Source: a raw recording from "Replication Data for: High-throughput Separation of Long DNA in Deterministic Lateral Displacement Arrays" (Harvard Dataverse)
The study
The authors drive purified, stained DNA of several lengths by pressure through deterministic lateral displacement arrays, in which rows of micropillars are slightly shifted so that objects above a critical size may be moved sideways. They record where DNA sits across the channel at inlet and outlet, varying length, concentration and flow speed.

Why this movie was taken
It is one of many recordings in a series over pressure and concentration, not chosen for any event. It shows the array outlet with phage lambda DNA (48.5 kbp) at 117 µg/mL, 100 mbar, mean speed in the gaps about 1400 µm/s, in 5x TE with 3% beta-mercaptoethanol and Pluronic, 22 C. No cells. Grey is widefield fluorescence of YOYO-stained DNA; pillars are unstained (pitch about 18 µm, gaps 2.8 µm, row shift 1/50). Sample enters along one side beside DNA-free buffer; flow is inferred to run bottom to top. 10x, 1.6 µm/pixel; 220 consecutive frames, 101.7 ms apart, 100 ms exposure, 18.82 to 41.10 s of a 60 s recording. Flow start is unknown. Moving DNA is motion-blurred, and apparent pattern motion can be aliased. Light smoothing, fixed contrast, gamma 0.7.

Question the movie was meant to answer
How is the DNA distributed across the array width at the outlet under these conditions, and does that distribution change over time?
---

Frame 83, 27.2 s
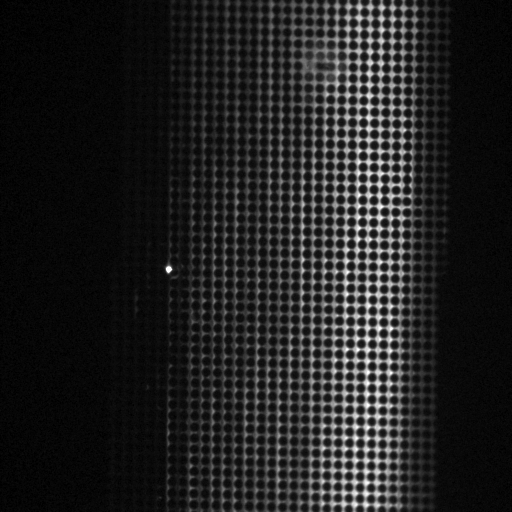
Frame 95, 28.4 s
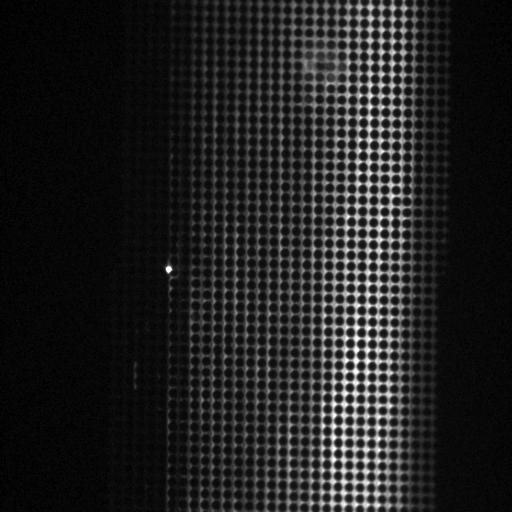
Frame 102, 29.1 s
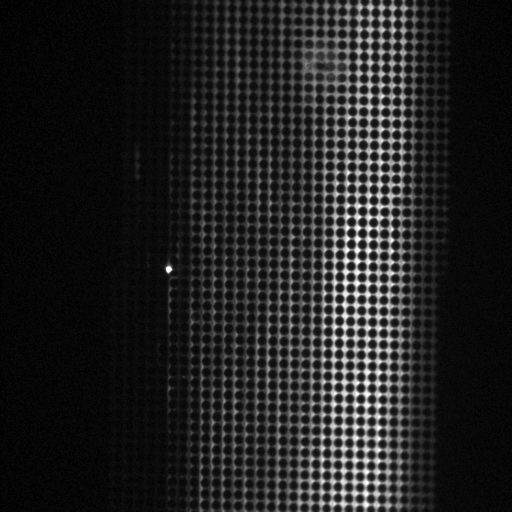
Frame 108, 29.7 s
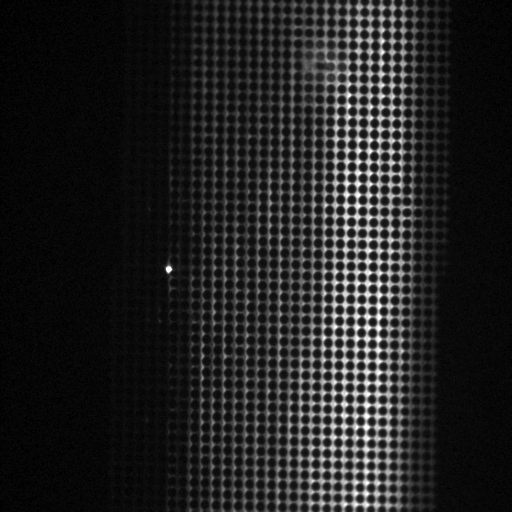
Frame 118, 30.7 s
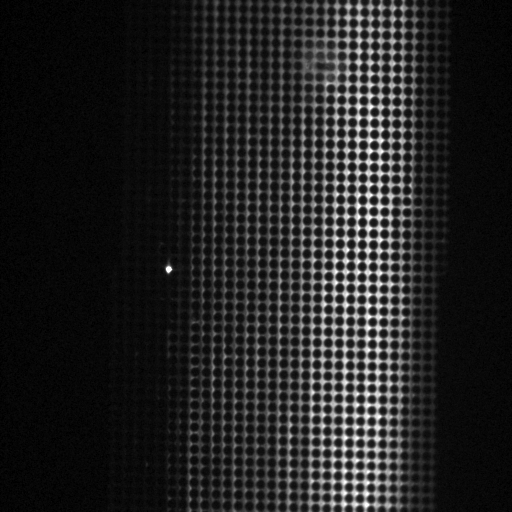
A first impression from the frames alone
DNA keeps to its pillar column for about 40 rows, so it is fully bumped at this concentration. Seen: isolated objects (24.9-26.5, 28-29.5, 33.8-34.9 and 39.6-41.1 s) and a density step stay in one column, while the side walls step by about 0.8 lane over the same distance. Companion recordings cited in the notes show streaks changing lanes about once per 50 rows at 6 µg/mL and 500 mbar, but mostly keeping to columns at 117 µg/mL and 500 mbar. Inference: crowding may switch lambda DNA from following the flow to bumping, perhaps by changing coil stretch or the local flow. The companion comparison is not visible in these frames.

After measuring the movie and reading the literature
Displaced DNA edge keeps its pillar column
In one concentrated DNA recording the sideways-displaced part of the stream (11 of 11 lanes) stays in its pillar columns for about 40 rows, but most of the DNA lies elsewhere and was not shown to do so; a matched-speed pair of other recordings suggests that concentration matters, with the cause untested.

First, what could not be tested. There is no dilute recording at 100 mbar, so the main movie has no speed-matched control. No passive tracer was present, so DNA moving along columns cannot be told from fluid doing so. Each condition has one recording.

Material following the flow changes pillar column once per 50 rows; material pushed by pillars keeps its column. About 46 rows are in view.

The isolated objects do keep their column, 5 of 5 bright ones over 35 rows, though fainter ones often do not travel straight through. The bright ones appear to be aggregates, and 3 bright objects at 6 ug/mL keep their columns too. They are no evidence about crowding; the reader's own refutation condition is met for them.

The dense lanes flicker, and the flicker can be followed upstream to downstream. In the main movie the displaced flank keeps its columns in 11 of 11 lanes, in both halves of the excerpt, and its mean profile does not shift relative to them over 29 rows. But the flank carries 27% of the signal. For the 71% nearer the sample wall the tests disagree: the mean profile shifts at least as fast as the flow would carry it, three lanes keep their column by flicker, and the remaining nine are undecided. 'Fully bumped' therefore does not describe the stream.

The concentration effect rests on the companion movies. At 500 mbar and 117 ug/mL, 18 of 18 lanes over most of the stream keep their columns, while 4 of 8 nearest the sample wall shift. At 6 ug/mL, 9 of 10 significant lanes shift at 500 mbar and 10 of 11 at 1000 mbar. Speeds at 500 mbar are similar, and at matched position the contrast is 4 of 4 against 0 of 4. Shorter distances discriminate poorly.

Could processing produce this? The flicker test uses single frames after undoing the gamma, and smoothing of 0.5 px is far below a lane; the dilute controls give the opposite answer under the same processing. The mean profiles average all frames and may carry illumination, edge or dust bias on the sample-wall side. A 22 s middle excerpt cannot show start-up or drift.

Low-speed crowding gives no net gain: mean outlet position is 0.33 of the width here, against 0.41 for dilute DNA at 50 mbar, as the paper's text says. The cause at 500 mbar is untested; collective or elastic effects, which the authors already propose, seem likelier than coil stretch. The nearest paper opened is the source itself; what is left as new is the lane-by-lane reading and its unevenness across the stream. A passive bead and dilute labelled lambda in unlabelled lambda, in one chip at matched speed, would decide.

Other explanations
1. Isolated objects bump because they are aggregates. FOR: brightness of tens to hundreds of molecules; 3 bright objects at 6 ug/mL also keep columns. AGAINST: depth and illumination are not calibrated. About 0.9; it removes them as evidence for crowding.
2. Survivorship: flank DNA is there because it bumps. FOR: column-keeping is clearest on the displaced flank in 2 of 2 concentrated movies. AGAINST: position-matched contrast, 4/4 v 0/4. Contributes 0.6; explains the whole contrast 0.15. For the 100 mbar movie alone it cannot be excluded.
3. The fluid itself drifts along the columns. FOR: the x>310 lanes are about a third slower; the paper says short DNA takes trajectories similar to concentrated lambda; flow inside DNA waves can differ from bulk flow. AGAINST: the sample-wall side does not drift so. About 0.3; needs a tracer.
4. Chip or mounting differences. FOR: columns are tilted differently between concentrations. AGAINST: tilt cancels in column coordinates. About 0.1.
5. Aliasing or lane cross-talk. AGAINST: lag grows with distance, offset -1 is near null, controls give +1. Below 0.05.
6. Clumps, not bulk DNA, carry the flicker. FOR: fluctuations of 7-15% exceed counting noise. AGAINST: mean-profile shift agrees on both flanks and in both controls. About 0.15.
7. Illumination, edge or dust bias of the mean profile, chiefly for x>310. FOR: that fit is dominated by the steep right edge; a dust ring lies near x~315, y~62; narrower fits scatter (0.72-1.46). AGAINST: shift grows with distance, survives a dust-free band and both halves. About 0.25.

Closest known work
Nearest, PMC9611613 (opened; source): same conditions, same direction of the concentration effect at high speed. New here: only the lane-by-lane reading at the outlet and its unevenness across the stream.
PMC5827740 (opened, passages): beads in DLD switch from zigzag to displacement mode as fluid elasticity rises with flow rate. Same kind of switch; rigid beads in PVP or xanthan, N=5-8, not the polymer itself.
PMC10603618 (opened, passages): same group, concentrated lambda; viscoelastic waves whose local flow direction differs from bulk flow, said to improve or worsen DLD sorting. No lane crossing in the passages read.
PMC10893274 (opened, passages): waves in quadratic and hexagonal arrays; attributes vertical stripes partly to sample concentration fluctuations, as used here for tracking.
PMC6110767, PMC6630740 (abstract only): flow lanes and zigzag/displacement modes; no DNA crowding.

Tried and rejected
- Whole-width mean-profile shift: 0.54-0.94 lanes in four movies and 1.38 in the 50 mbar one, mixing regions; replaced by local fits. The local fit for x 250-350 at 500 mbar hit its bound and was not used.
- My first draft said that the core of the main stream follows the flow. Narrowed after checks: x 310-345 keeps its lane by flicker (3 of 3), x 345-440 is undecided by flicker, and only the mean profile shows slip.
- Per-lane regression in main over 38 rows is noisy (-0.8 to 1.3); not used as a fraction.
- Automatic straight-track census misses stalling tracks; no bump fraction taken.
- 6 ug/mL, 50 mbar as slow control: too weak over 38 rows.
- Density step at x~168-180 lies beside a stuck bright spot at y~265; not used as evidence.
- A check and a check failed (missing module, coding error); rerun as checks. The printed output of a check was cut before the last 1000 mbar lines.

